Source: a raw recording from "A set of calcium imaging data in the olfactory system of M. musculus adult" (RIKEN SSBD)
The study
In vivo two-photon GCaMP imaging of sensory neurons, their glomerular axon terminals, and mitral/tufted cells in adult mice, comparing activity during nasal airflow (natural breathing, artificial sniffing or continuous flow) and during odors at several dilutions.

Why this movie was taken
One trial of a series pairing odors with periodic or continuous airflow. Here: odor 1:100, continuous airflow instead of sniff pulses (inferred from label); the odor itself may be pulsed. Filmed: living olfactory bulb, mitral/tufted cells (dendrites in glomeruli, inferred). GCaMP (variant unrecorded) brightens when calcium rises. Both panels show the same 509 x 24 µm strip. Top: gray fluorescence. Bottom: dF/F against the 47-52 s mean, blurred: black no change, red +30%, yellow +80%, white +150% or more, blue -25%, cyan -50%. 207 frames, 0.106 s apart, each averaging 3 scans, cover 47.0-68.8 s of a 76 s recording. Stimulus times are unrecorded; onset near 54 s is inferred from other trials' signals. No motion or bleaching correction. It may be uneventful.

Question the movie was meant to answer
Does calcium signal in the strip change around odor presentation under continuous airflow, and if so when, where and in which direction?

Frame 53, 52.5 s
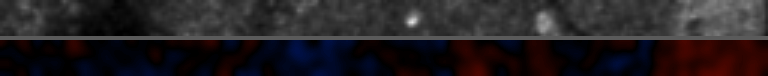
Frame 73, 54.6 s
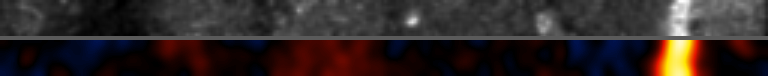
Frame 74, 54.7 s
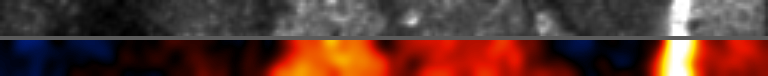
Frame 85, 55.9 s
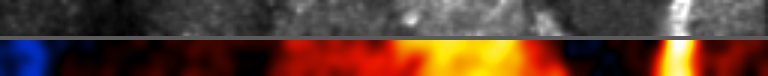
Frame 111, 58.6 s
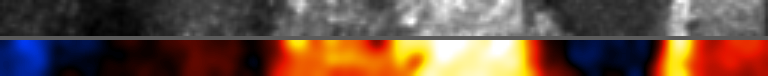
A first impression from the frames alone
The tuft that starts stronger is quickly overtaken, so the order of activation and final strength disagree. At 54.7 s the eventually weaker tuft is at about 40-60% and its neighbour at 30%, but by 55.0 s they are at about 90% and 130%. Over the next pulses the first falls to peaks of 60-70% while the neighbour holds nearly 150%. In other work, stronger sensory drive often brings earlier responses, so the reversal suggests that adaptation, feedback inhibition or recurrent excitation differs between glomeruli. Lateral inhibition from the later tuft could also curb the earlier one. A code in early order would then carry different information from one in sustained amplitude.

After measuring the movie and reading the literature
The faster-rising tuft is soon overtaken
In a living mouse's smell centre, one of two neighbouring input zones brightens faster when an odor arrives and the other then overtakes it in all six recordings, but the later one stays brighter only in the three recordings labelled ethyl hexanoate, where the two may in fact start almost together.

The weak point comes first. In the odor this movie shows, the two tufts may start almost together. When start and climb are fitted separately, the start differs by 0.04 s or less in 3 of 3 ethyl hexanoate movies, less than one frame. What is secure is that the left tuft (A) reaches half of its first peak sooner, and the right tuft (B) climbs for longer and higher.

In the main movie A and B stand at 48% and 28% at frame 74, 89% and 70% at frame 75, and 91% and 128% at frame 76. A then falls to peaks of 60-75% while B holds near 145%. The first reader's numbers are right. Raw fluorescence crosses too. Two halves of one tuft differ by 0.01 s, and simulated tufts with equal start and shape by less than 0.02 s, against 0.109 s between tufts. Frame averaging therefore did not make the half-rise lag, though it hides the exact start.

A reaches half-rise first and is then passed by B in 6 of 6 movies. A is clearly stronger at first in 5 of 6; B's first peak is clearly higher in 5 of 6, with Hex_5 a tie. The title's claim, that order and final strength disagree, holds in 3 of 6, all ethyl hexanoate. In 3 of 3 'Hex' movies A starts clearly first (fitted 0.15-0.17 s) and also ends stronger, as B fades. Where order is well resolved, it agrees with final strength.

With ethyl hexanoate the lag exists only in the first pulse and its loss survives a correction for lingering calcium in Hex_1 and Hex_2. In the 'continuous' trials the pulsing appears only with odor.

The cause is untested. The simplest inference is that each glomerulus-odor pair has its own rise time, gain and adaptation, partly inherited from sensory input. The switch of behaviour with odor argues against fixed indicator differences. Inhibition between tufts is not shown: correlations are absent or positive with ethyl hexanoate, and negative but confounded with 'Hex'. Sensory-terminal imaging, silencing and dilution series were not available.

The nearest paper opened, PMC8059884, already describes odor- and glomerulus-specific latencies, adapting and facilitating trains, and changing relative patterns in the same structures. Another states that stronger need not mean faster; a third finds that on average stronger is earlier. The source paper could not be opened. This is one pair of tufts, six trials, apparently one field: a modest new example of a known kind.

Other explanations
1. Simultaneous start with a slower, taller climb in B (ethyl hexanoate only): about 50% for the order. Equal onset with B time constant 0.2-0.3 s gives 0.030-0.050 s lag in simulation, short of 0.095-0.109 s in Hex_1/2 but close to 0.054 s in Hex_4. So it is at least a large part. It fails for 'Hex'.
2. Inhibition of A by B or other tufts as a contributor: about 25%. For: A declines after B rises with ethyl hexanoate and recovers while B fades with 'Hex' (Hex_7 1.31 to 1.95). Against: rank correlation of A peaks with preceding B level is 0.07, 0.07, 0.90 with ethyl hexanoate; it is -0.63, -0.48, -0.43 with 'Hex', confounded with pulse number.
3. Recurrent or external tufted cell excitation prolonging B's climb: about 20% as contributor; untested.
4. Indicator kinetics, saturation or expression as the whole cause: about 5%; behaviour changes with odor in the same pixels, and at most 0.7% of A/B gray pixels saturate. Expression could still scale B against A.
5. Projection, averaging, scan order, baseline division: under 3% for the half-rise lag. See simulation, within-tuft nulls and raw crossing. The 3-scan average and 0.106-s frames do hide the exact start, and percent values depend on display offset.
6. Air pulses driving it: unlikely; in 'Con' the 0.6-s modulation of the right tuft is 0.03-0.07 before, 0.27-0.29 during and 0.02-0.05 after odor, but 0.26-0.29 throughout in 'Per'.

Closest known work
Nearest: PMC8059884 (passages opened). Same: glomerular tufts, one odor, different latencies, adapting versus facilitating trains, odor-specific, relative pattern changing after first sniffs, input and output highly correlated. Differs: I found no pair crossing within the first pulse in the passages read. What is left as new is only this individual pair.
PMC6768483 (passages opened): sensory input; stronger responses need not be faster. Regional map, one animal.
PMC6597857 (passages opened): glomerulus- and odor-specific latency, rise time and duration; 0.25 Hz inhalation.
PMC6397951 (passages opened): glomerulus-set latencies over about 150 ms; interneurons.
PMC12236928 (passages opened): average trend opposite, larger amplitude with earlier onset; earlier glomeruli suppress later ones.
PMC3610170 (passages opened): output-cell dynamics; nothing closer found.

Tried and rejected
A single lag-and-gain template fits the first pulse (0.105 s, gain 1.6, R2 0.98) but not the train (R2 0.33). Constant lead of A in every pulse: rejected for ethyl hexanoate; in Hex_4 B even leads slightly later (-0.02 to -0.055 s). General conflict of order and final strength: rejected, 3 of 6. Resolved onset difference for ethyl hexanoate: not obtained. B-to-A inhibition from pulse correlations: inconclusive, partly contrary. Per-pulse lags in Hex_5/6 after pulse 1 are not interpretable because B has few peaks; sinusoid fit 0.22 s with R2 0.59-0.64. One run failed and was redone. The earlier resampling interval reflects pixel sampling, not trial variance.

